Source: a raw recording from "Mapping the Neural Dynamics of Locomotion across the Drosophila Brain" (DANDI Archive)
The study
The authors image the whole brain of head-fixed adult female Drosophila for 30 minutes by volumetric two-photon microscopy, while each fly is free to walk or rest on a tracked ball.

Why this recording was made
It is one of many flies (fly_087, 3-4 days old), filmed to relate brain activity to spontaneous walking; no stimulus is described. nSyb-Gal4 drives GCaMP6f in all neurons (brighter means more calcium); the genotype also carries myr::tdTomato. Dorsal is up, optic lobes at the sides. Top left: raw fluorescence averaged through depth, not motion corrected, 2.01 µm per pixel. Other panels: motion-corrected, high-pass filtered, z-scored, atlas-aligned signal in anterior (top right), middle (bottom left) and posterior (bottom right) slabs, smoothed in space and over 3 frames. Fine mottling is photon noise; single neurons are not resolved. The 152 frames run from 0 to 80.33 s at 1.9 volumes per second, an excerpt from late in the session with variable ball movement. Ball tracking (2 s means) shows mostly walking, up to about 7 mm/s, with forward speed near zero at 8-10, 42-44, 50-54, 68-70 and 76-78 s; turning continued at 76-78 s.

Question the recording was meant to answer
Where in the brain, if anywhere, does neural activity relate to starting to walk, forward speed and turning?

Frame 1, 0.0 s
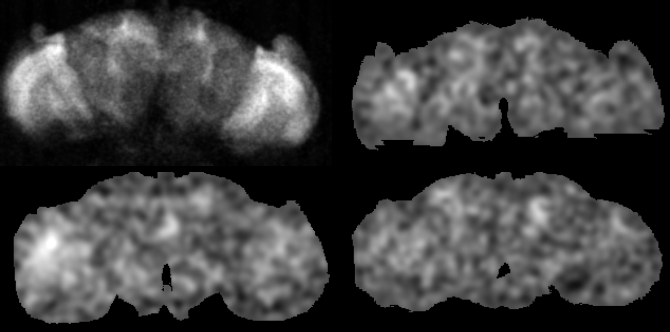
This is the whole brain of an awake female fly, in which nearly every neuron carries GCaMP6f, so each patch of signal pools calcium from many neurites and synapses. The optic lobes flank the central brain, whose neuropils process odour, memory, heading and motor commands. The gap in the ventral midline is where the oesophagus passes through. Descending neurons carry commands from the brain to leg circuits in the nerve cord, while ascending neurons report movement back. Work in other walking flies shows that walking raises activity across much of the brain, with turning adding side-biased signals. This excerpt tests where such changes accompany starts, speed and turns.

According to the tracking, the fly is walking now, but its brain is not uniformly active: most central neuropil sits at middling z-scores with noise-like mottling. Neurons in one optic lobe stand out, strongest in the middle slab and weaker in the anterior one, while the opposite lobe is only mildly raised. This could reflect visual motion or a turn-related signal, but one frame cannot separate these. A smaller midline patch above the oesophagus lies about where the central complex should be, probably heading or locomotor activity, if not noise. The strong raw fluorescence of both lobes mainly reflects indicator abundance and dense neuropil, not necessarily high firing.

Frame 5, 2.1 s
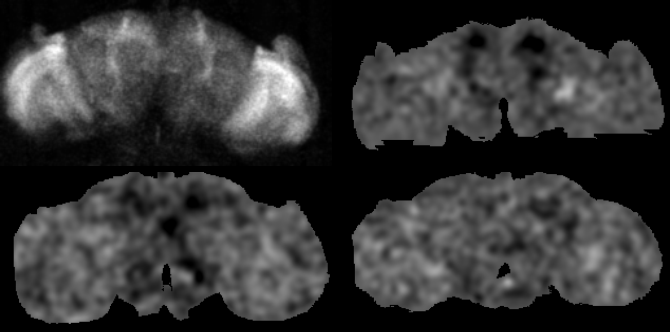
The neurons of the one-sided optic lobe are losing their extra calcium. The lobe stays high until about 1.1 s, fades by 1.6 s and is near its neighbours' level at 2.1 s, so the earlier asymmetry was a transient. GCaMP6f decay and smoothing over three frames blur its true end. The fly's forward speed barely changes (means of 4.4 and 4.2 mm/s before and after 2 s), whereas its turning speed falls from 54 to 17 degrees/s. A turn that ends, or the visual motion it causes, therefore fits better than a steady walking signal, although turn direction is not reported.

From about 1.6 s, the central brain develops focal lows: a roughly paired dorsal set in the anterior slab, probably near the mushroom body lobes, and midline patches, including where the central-complex candidate stood out earlier. Raw fluorescence dims at the same dorsal pair while the brain moves by less than about 0.3 µm in the image plane, so a sideways or vertical shift is an unlikely cause. Reduced firing as turning slows is the simpler reading, but a shift in depth is not excluded.

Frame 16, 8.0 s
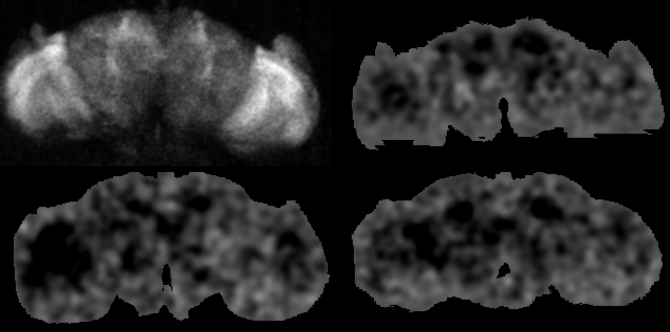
As the fly slows to a stop, its brain loses calcium signal across many regions. By 8.0 s all three slabs are darker. The deepest low is in one optic lobe's middle slab, extending into the anterior and posterior slabs, while the other lobe falls less. The deeper lobe is the one that led at 0 s; it had dipped at 2.7-3.2 s, was raised at 4.3-5.9 s during walking, and was back near its surroundings at 6.9 s. Less walking-related drive or less visual motion could explain the fall, which is slow enough for GCaMP6f to follow. Because the same lobe now both rises and falls further than its partner, the asymmetry may partly be larger swings on that side, rather than a separate turn or visual signal.

The paired dorsal lows had gone by 4.3 s, then returned at 6.4-6.9 s, ahead of the lobe. The central fall starts while the fly is already slowing: mean forward speed drops from 6.0 to 1.2 mm/s between 4-6 and 6-8 s, and turning from 60 to 28 degrees/s. It therefore accompanies deceleration, and 2 s means cannot show a lead. The brain moves by less than about 0.3 µm in the image plane over 6.4-8.0 s, so displacement in that plane is unlikely to make these lows.

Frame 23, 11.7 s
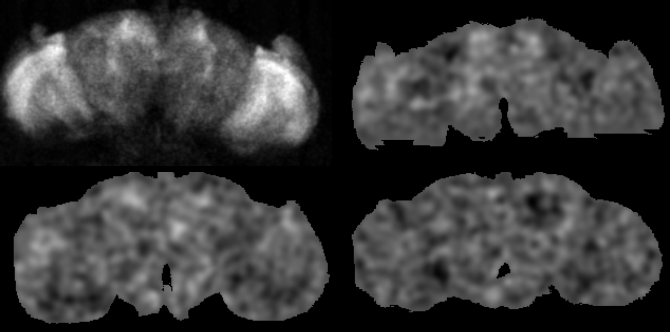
The fly's brain goes through a deep, brief calcium trough during the pause, then recovers as walking resumes. The lows deepen to about 9.0-9.6 s, still worst in the same optic lobe but now also reaching the other lobe and the posterior central brain. By 10.6 s, with forward speed back to a mean of 4.4 mm/s, most neuropil is nearing its surroundings, except the paired dorsal sites. These follow at about 11.2 s, slightly after the optic lobes, and the middle slab is raised by 11.7 s. This timing fits the loss and return of walking-related drive, though 2 s averages cannot say whether brain or legs lead.

The ventral brain around the oesophagus is largely spared. Beside it, one-sided patches brighten at 8.5-9.6 s, on the side of the darker lobe, so this is not uniform silencing. A postural signal is possible, but the brain also shifts by about a micrometre at 9.0 s, which could contribute.

The paired posterior dorsal lows, probably near the mushroom body calyces, outlast the rest, while anterior dorsal neuropil flips to paired highs at 11.7 s. The brain is steady by then (under 0.3 µm in the image plane), so late-returning input to the calyces is more likely than such a shift; a depth shift remains possible.

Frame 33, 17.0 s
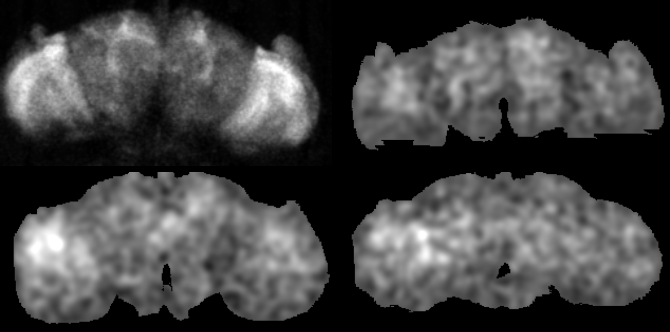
While the fly keeps walking, neurons in one optic lobe build up calcium, followed by a broader rise in the central brain. After returning close to baseline at 12.8-13.3 s, the lobe rises diffusely at 14.4 s and is strong by 14.9-15.4 s in the middle and posterior slabs. It eases slightly at 16.0 s and is high again at 17.0 s, while the opposite lobe rises less. At 15.4-16.0 s the signal also reaches medially toward the central brain, perhaps along visual output pathways. The rise accompanies both faster turning (from 54 to 91 degrees/s at about 14 s) and faster walking (3.6 mm/s, then 7.1 mm/s from 16 s), so turning, forward drive and visual motion cannot be separated here. It is also the lobe that fell furthest at 9 s, so the asymmetry alone does not show a turn.

By 17.0 s, dorsal anterior neuropil and the central-complex candidate are also raised, consistent with added locomotor or heading drive.

The anterior highs paired with posterior dorsal lows recur briefly at 14.4 s, so that pattern is not specific to restarting after a pause. The brain moves only about 0.5 µm in the image plane, so such a shift explains the pattern poorly.

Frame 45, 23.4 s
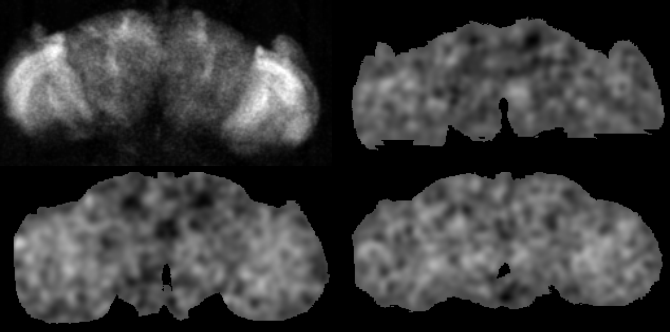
One optic lobe holds its high calcium for about three more seconds of walking, then loses its lead over the other in steps. It stays strong in the middle slab until 20.2 s, when dorsal central neuropil on the same side is also raised in all three slabs. By 21.3-21.8 s it has eased, it rises slightly again at 22.3-22.9 s, and it falls to match the other lobe by 23.4 s. The opposite lobe stays mildly raised throughout. The fly's turning speed does not fall over this stretch (68, then 77 degrees/s), whereas its forward speed drops from 7.1 mm/s at 16-18 s to 4.5 and then 2.7 mm/s. The loss therefore fits weakening forward drive better than the end of a turn.

At 23.4 s, paired dorsal lows return in the anterior and middle slabs, with a midline low at the central-complex candidate, much as at 2.1 s. These lows therefore do not require a tracked stop, though they come during slow walking (2.6 mm/s). Raw fluorescence at the dorsal pair dims with them while the brain's position in the image plane is steady to within 0.2 µm, so they probably report reduced firing unless the brain moved in depth.

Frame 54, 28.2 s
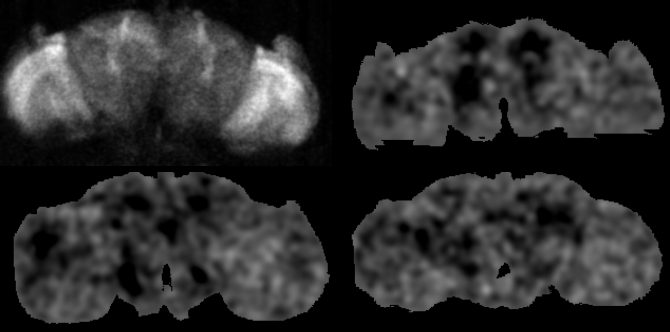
The fly's central brain brightens briefly, then drops into a patchy trough as it slows without stopping. Posterior dorsal neuropil, probably near the mushroom body calyces, shows paired highs at 25.5 s, when the central-complex candidate also recovers from its low. Dorsal neuropil peaks at 26.1 s, and by 26.6 s the rise is broad and both optic lobes are raised in the middle slab, as extra locomotor or visual drive might produce during 26-28 s (4.4 mm/s).

By 27.7 s this reverses: lows return in paired dorsal neuropil and at the central-complex candidate, with new ones flanking the oesophagus. They deepen by 28.2 s, when one optic lobe, the same that fell furthest at 9 s, also develops a focal low while the other stays near its surroundings. Unlike the pause at 9 s, this trough includes ventral neuropil beside the oesophagus.

From 28 s the fly's mean forward speed falls to 1.7 mm/s and its turning to 28 degrees/s, so reduced locomotor drive can explain this trough as at a full stop. Raw fluorescence dims too, and the brain moves by less than 0.2 µm in the image plane at 27.7-28.2 s. Sharp lows recurring at the same sites therefore probably mark real neuropils, with a depth shift the main remaining alternative.

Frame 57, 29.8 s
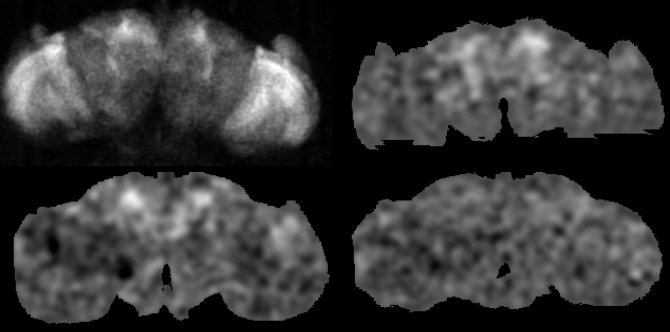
The fly's dorsal central brain rebounds from its trough to high signal within about 1.5 s, while one optic lobe follows later. The paired dorsal lows and the central-complex candidate's low persist at 28.7 s, are largely gone by 29.3 s, and by 29.8 s have become highs in the anterior and middle slabs. GCaMP6f can rise this fast, so renewed drive to these neuropils, probably including the mushroom body lobes, is plausible as slow walking (1.7 mm/s on average) gives way to a new effort, which a 2 s mean cannot time. Raw fluorescence brightens at the same dorsal pair, while the brain moves by no more than about 0.6 µm in the image plane. The flip from low to high at fixed sites therefore looks like activity rather than a sideways or vertical shift.

The optic lobe's low instead deepens and spreads through 28.7-29.3 s, extending into the same side of the posterior central brain, then largely recovers by 29.8 s. It outlasts the dorsal lows by about half a second, so visual circuits may regain drive after central ones. A small low beside the oesophagus on that side persists.

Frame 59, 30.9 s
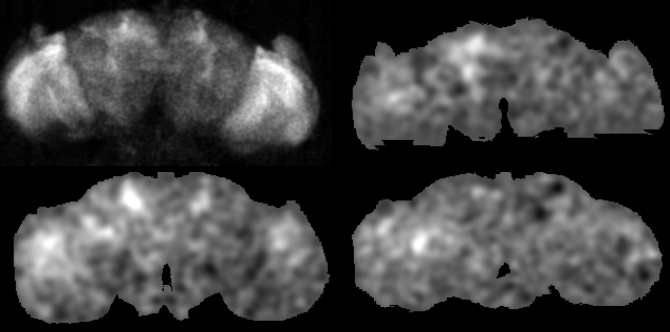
The fly's brain activity becomes lopsided as it walks faster and turns strongly (6.3 mm/s and 96 degrees/s from 30 s). The optic lobe that was low at 29.3 s rebounds past its surroundings within about a second. It is near or just above baseline at 30.3 s and high by 30.9 s in the middle slab, more weakly so in the anterior one. A focal high appears on the same side of the posterior slab, and patches in the lateral central brain brighten too, perhaps along visual output pathways. The opposite lobe stays only mildly raised.

The dorsal highs remain paired in the middle slab but become stronger on the rising lobe's side, where the focus peaks near 30.3 s. In the anterior slab the partner fades, and small posterior dorsal lows appear opposite. The central-complex candidate weakens but is still raised.

This pairing of lobe and same-side dorsal signal resembles 20.2 s and fits turning or visual motion during walking, though turn direction is not reported and this lobe also swings further at other times. The brain moves by less than about 0.5 µm in the image plane, and raw fluorescence of the lobe rises, so a shift or tilt is not needed to explain it.

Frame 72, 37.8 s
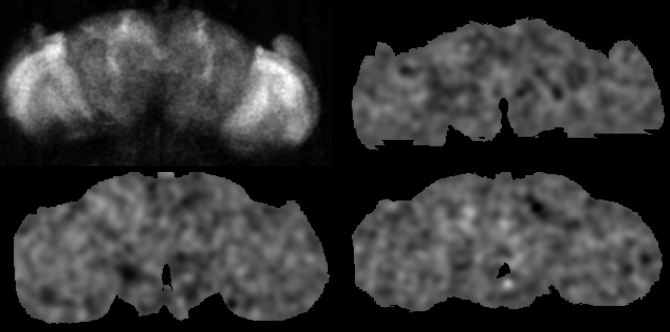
The fly's lopsided optic-lobe response peaks and collapses within about two seconds, and the brain then settles near baseline while walking continues. The leading lobe is strongest at 31.4-31.9 s in the middle slab, with its posterior focus also brightest, then falls by 33.0-33.5 s. A mild, diffuse excess lingers to about 36.7 s and is nearly gone by 37.8 s. The fly's turning speed falls from 96 to 36 degrees/s at about 32 s while forward speed hardly changes (6.3 to 5.8 mm/s), so this collapse fits the end of a turn, or of the visual motion it caused. Walking evidently does not require a raised z-scored signal, although high-pass filtering would remove steady walking activity.

Dorsal central neuropil follows its own course. The same-side focus has weakened by 31.9 s. A new burst begins on the opposite side at 35.6 s, becomes bilateral at 36.2 s, when the central-complex candidate brightens with it, and fades first on the opposite side, leaving the first side brighter at 36.7 s. The optic lobes do not respond, which weakens the lobe-dorsal pairing noted at 30.9 s. By 37.8 s those highs are gone, with small lows beside the oesophagus and in one-sided posterior dorsal neuropil.

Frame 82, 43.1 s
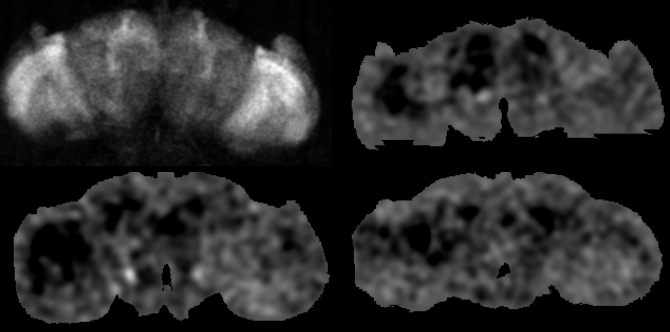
The fly's brain passes from a brief dorsal activation during walking into a deep calcium trough as it stops. Dorsal neuropil starts rising at 38.8 s, and by 39.4 s paired highs, probably near the mushroom body lobes, and the central-complex candidate are bright, while the fly walks at about 5 mm/s and turns at 81-85 degrees/s. The midline high fades first, the dorsal pair by 41.5 s. From 42.0 s the same sites turn low, and by 43.1 s the lows are deep in all three slabs. One optic lobe, the one that fell furthest at 9 s, drops abruptly between 42.0 and 43.1 s, while the other falls only modestly.

This second trough at a tracked pause strengthens the link to lost locomotor drive, with turning also falling to 11 degrees/s. Because the same lobe is again the deeper one, the asymmetry need not mark a turn. The dorsal decline begins around the onset of the pause, so which leads is unresolved.

Patches flanking the oesophagus do the opposite, going from low at 40.4 s to bright at 42.6-43.1 s, more strongly beside the dark lobe. That resembles the 9 s pause and could reflect stopping or postural signals; the brain stays within about 0.3 µm in the image plane, so a sideways or vertical shift is unlikely.

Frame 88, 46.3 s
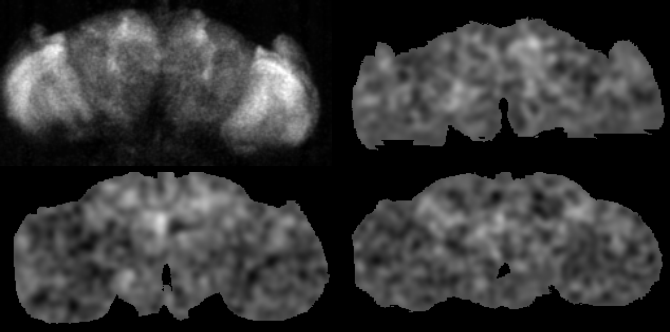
The fly's central brain rebounds abruptly as walking resumes, while one optic lobe recovers more slowly. The trough is still deepening at 43.6 s, spreading through posterior dorsal neuropil, and persists there at 44.2 s when anterior neuropil is already recovering. By 44.7 s the dorsal lows are gone and paired posterior dorsolateral foci are bright, fading by 46.3 s. This fits a return of locomotor drive: at 44-46 s the fly moves slowly forward (2.0 mm/s) while turning at 63 degrees/s. Whether brain or legs lead is unresolved.

The central-complex candidate brightens on one side of the midline from 44.2 s, beside a persisting low. With the fly turning and the brain moving by less than about 0.5 µm in the image plane, a local heading or turning signal is a reasonable guess. The darkest lobe stays low until 45.8 s and mildly low to 46.3 s, perhaps awaiting visual drive.

The patch beside the oesophagus on that lobe's side peaks again at 45.2-45.8 s, during tracked movement, so my earlier suggestion of a stopping signal is weakened. A turn or postural signal remains possible.

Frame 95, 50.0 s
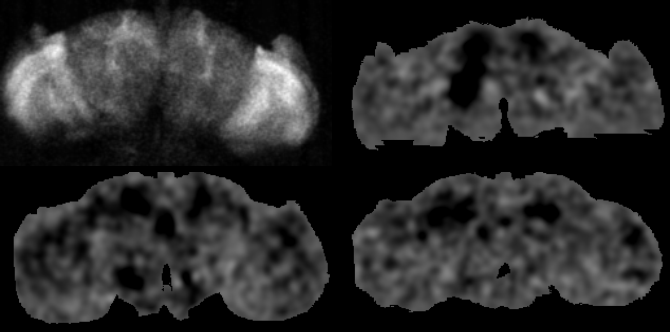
The fly's central brain enters another calcium trough just before the tracked pause, after a brief walking-phase rise. The central-complex candidate stays bright until 46.8 s and begins to fade at 47.3 s, while paired posterior dorsal neuropil, probably near the mushroom body calyces, peaks at 47.9-48.4 s. The previously dark optic lobe recovers past baseline by 47.9-48.9 s, then falls by 50.0 s, as renewed and then lost visual or locomotor drive might produce.

Lows start on that lobe's side at 48.9 s, in anterior and dorsal neuropil and beside the oesophagus. They reach the central-complex candidate and opposite dorsal neuropil by 49.5 s and are deep in dorsal and midline neuropil of all slabs by 50.0 s. The fly's turning speed has by then fallen from 108 to 39 degrees/s while its forward speed still averages 3.5 mm/s. Falling drive could therefore precede stopping, but slowing within the 2 s mean could also explain it. The brain stays within about 0.2 µm in the image plane at 48.9-50.0 s, so the sharp, recurring lows are unlikely to come from such a shift.

Ventral tissue that brightened at 43.1 s now darkens, further weakening it as a stopping signal.

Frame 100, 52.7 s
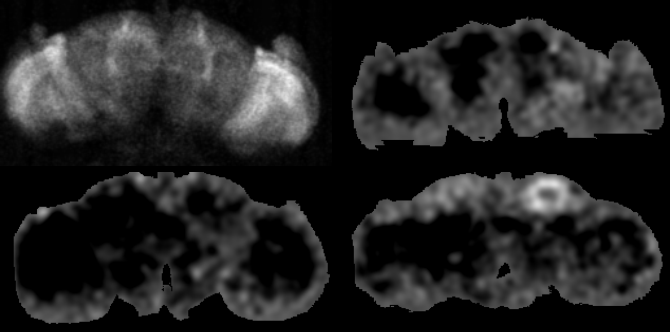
The stopped fly's brain sinks into its broadest and longest trough so far, and the loss now reaches both optic lobes. The fly is truly still, with forward and turning speeds both near zero. The lobe on the side where the lows began falls first, from 50.5 s, and is deeply low by 51.1 s, along with same-side central neuropil. The opposite lobe follows and is deep by 51.6 s, unlike at the 43 s pause. Spread over about two seconds, this fits fading locomotor and visual drive plus GCaMP6f decay. Raw fluorescence dims in both lobes too, more in the first, so this is not only a normalisation effect. The most ventral tissue is largely spared.

From 52.1 s, posterior dorsal tissue does the opposite: a one-sided ring with a dimmer centre brightens, while the other side rises diffusely. The brain makes its largest movement so far, of more than a micrometre, at 52.7 s, and smoothing over three frames would spread its effect to 52.1 s. Vertical displacement of a rounded structure therefore probably makes the ring. Kenyon cell bodies around a mushroom body calyx, active at rest, remain a weaker alternative.

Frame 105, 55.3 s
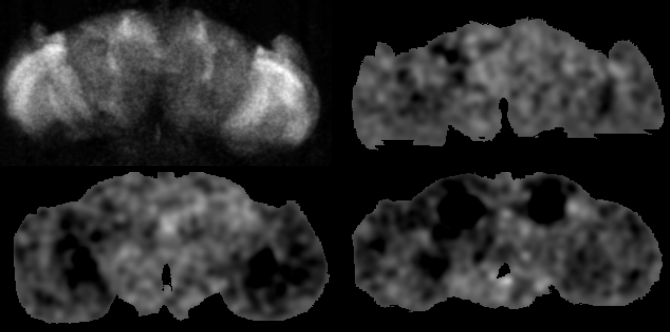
The fly's central brain recovers as movement resumes near 54 s, while both optic lobes lag. The trough is still deep at 53.7 s, in both lobes of the middle slab. From 54.3 s signal returns to the midline and to the side opposite the lobe that fell first. By 54.8 s the middle slab's central neuropil is largely restored there, and the lobes follow from 55.3 s with focal lows left. The fly restarts mainly by turning (101 degrees/s, with 2.0 mm/s forward), so turning-related or general locomotor drive could reach central circuits before visual drive rebuilds. The side that fell first also recovers last, as at 46 s. Smoothing and 2 s averages leave brain-leg order open.

Tissue around the oesophagus brightens posteriorly, perhaps from movement feedback or motor preparation; in other flies some regions around the oesophagus become active before walking starts (PMC10168698).

The posterior dorsal ring fades by 53.2 s, and paired, sharply rounded lows occupy that region by 55.3 s, probably at the calyces. The brain moves by 1-3 µm between 53.2 and 55.3 s, which probably sharpens these changes and weakens my suggestion of Kenyon cell activation at rest. Similar paired lows outlasted the 9 s pause while the brain was steady, so late-returning calyx input may also contribute.

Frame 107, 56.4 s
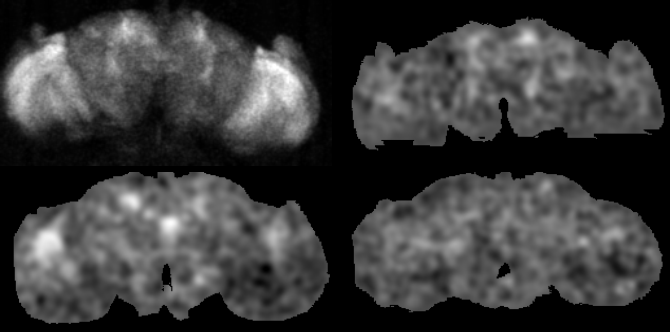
The fly's brain moves from recovery into a focal rebound during the first seconds of resumed movement. The lobe on the side that recovered last in the central brain overshoots: its middle slab has a dorsal focus at 55.9 s that is strong by 56.4 s, with a weaker mirror-image focus in the other lobe, whose ventral part stays low. Returning visual or locomotor drive could produce this while the fly turns fast (101, then 79 degrees/s) and its forward speed rises from 2.0 to 4.1 mm/s. It repeats the low-to-high rebound of 30.9 s in the same lobe, so larger swings on that side may explain the imbalance as well as a turn bias.

The central-complex candidate brightens by 55.9 s and holds, probably from heading or locomotor input. A same-side dorsal focus strengthens in the middle slab, while the anterior slab's brightest dorsal focus is on the opposite side, so central activity is not simply following the lobe.

The paired posterior lows shrink to small cores, then vanish by 56.4 s. The brain also settles back over the same second, from about a micrometre off its position to under 0.3 µm, so settling and restored input to the calyces are both plausible.

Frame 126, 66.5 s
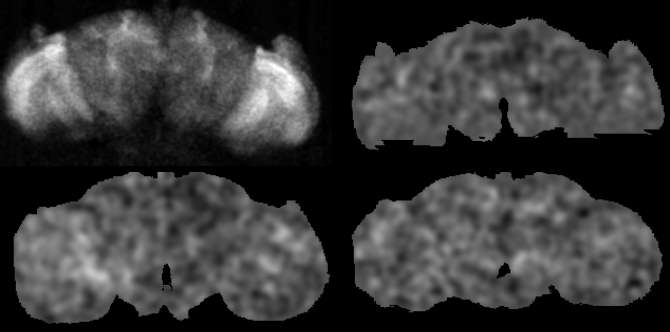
The fly's optic lobes respond together as it walks fast and steadily, independently of its dorsal central brain. Forward speed rises from 4.1 to 5.8-7.1 mm/s at 58-64 s while turning stays moderate (43-49 degrees/s). The mirror-image foci in the middle slab strengthen through 58.0-59.6 s, remaining stronger in the leading lobe, then weaken by 61.7 s. Such matched, local responses fit forward drive or visual motion shared by both sides, though the signal does not keep rising with speed.

The central-complex candidate weakens by 57.5-58.0 s, and paired dorsal lows appear at 59.6 s while both lobe foci are strong. Loss of walking drive alone would not explain this split, since speed is high; the brain also stays within about 0.5 µm in the image plane, so dorsal circuits probably follow another input.

Dorsal neuropil and the central-complex candidate rebound at 60.6-61.2 s and again at 62.8-63.3 s, when patches beside the oesophagus are also bright. By 64.9 s paired dorsal foci span all three slabs, perhaps reflecting bursts of locomotor, turning or heading input. They fade by 66.5 s, as speed falls toward 1.8 mm/s, leaving mild, diffuse excess mainly in and beside one lobe.

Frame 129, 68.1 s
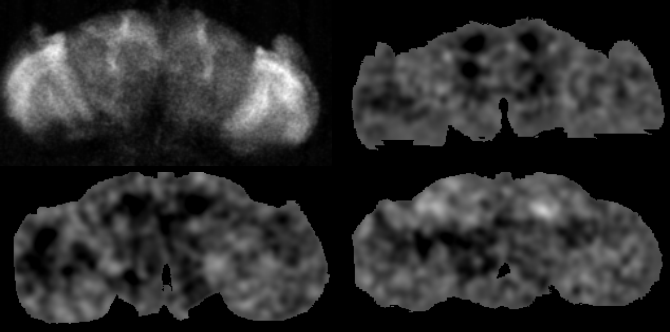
The fly's brain enters another calcium trough as it slows toward the tracked pause. One-sided dorsal neuropil dips at 67.0 s, lows become paired in the anterior slab by 67.6 s, and they are deep in the anterior and middle slabs by 68.1 s. The optic lobe that held the mild excess at 66.5 s loses it and then drops into focal lows within the last half second, with same-side posterior central neuropil, while the opposite lobe is mostly spared. Mean forward speed has already dropped from 5.7 to 1.8 mm/s at 66-68 s while turning continues (56 degrees/s), so this fits falling forward drive. The lobe that drops is again the one that swings most, so its lead need not mean a turn. The lows accompany slowing, and smoothing over three frames and 2 s speed averages prevent calling them a lead.

Posterior dorsal tissue instead brightens on both sides from 67.6 s, recalling the 52 s pause, so a rest-related response, perhaps in Kenyon cells, remains possible. Raw fluorescence of the dorsal streaks weakens along with the anterior z-scores, and the brain moves by less than about 0.5 µm in the image plane, so this time no such shift explains the opposed changes.

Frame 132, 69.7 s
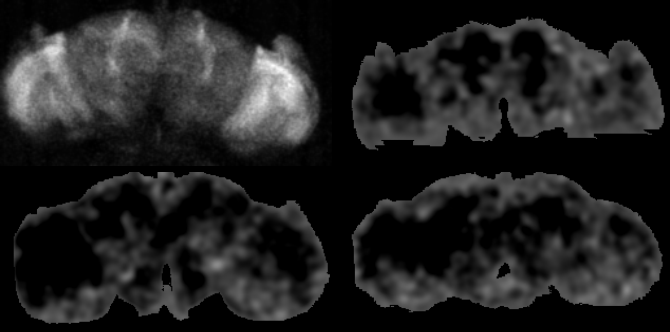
The fly's brain falls into a deep trough during the tracked pause, spreading from central neuropil and one optic lobe to much of the brain. Forward speed is zero and turning only 3 degrees/s. The leading lobe's focal lows merge across most of its middle slab by 68.6 s, then deepen in the anterior slab and join the posterior central low by 69.7 s. The opposite lobe follows more weakly from 68.6-69.2 s, as at the 52 s pause. All four tracked stops so far have come with such a trough, fitting lost locomotor drive. At each one the same lobe falls first and furthest, and it also rises furthest during walking, so much of the imbalance is probably a fixed difference in swing size rather than a turn or visual signal at each stop. Ventral neuropil is again largely spared.

The brain moves by no more than about 0.2 µm in the image plane while raw fluorescence of the leading lobe dims by about a tenth. Displacement in that plane cannot explain the deepening, though a depth shift remains possible.

Posterior dorsal tissue loses its brightening from 68.6 s, and deeper parts turn low by 69.2 s, while the fly is still tracked as stopped. This weakens my suggestion of a rest-related Kenyon cell response; any such signal was transient.

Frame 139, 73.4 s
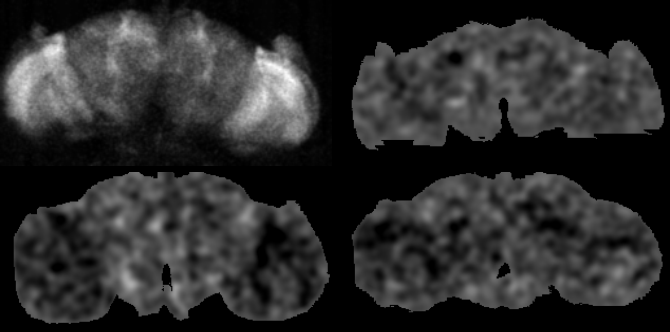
The fly's central brain recovers after the pause, and its optic lobes again lag. The trough deepens to about 70.2-70.8 s, when both lobes and dorsal central neuropil are low; the fly is still almost stationary then, with forward speed averaging 0.6 mm/s at 70-72 s. Signal returns around the midline by 71.3 s, and most middle-slab central neuropil is restored by 72.4 s, while both lobes still hold lows at 73.4 s. This repeats the 54 s order and fits locomotor drive reaching central circuits before visual drive rebuilds. The fly restarts more by turning (34, then 67 degrees/s) than by walking forward (1.5 mm/s at 72-74 s), and the exact restart lies within these averages, so a delay behind the legs is not established.

The patch beside the oesophagus on the darker lobe's side strengthens from 70.8 s, peaking near 72.9 s. Its recurrence around restarting, as at 45 s, suggests movement feedback, turning or posture-related input.

The central-complex candidate's small low outlasts its surroundings. Paired, rounded posterior lows, probably at the calyces, remain at 72.4-72.9 s and largely fill in by 73.4 s, as after the 52 s pause. The brain moves by no more than about 0.4 µm in the image plane here, so late-returning input is more likely than settling.

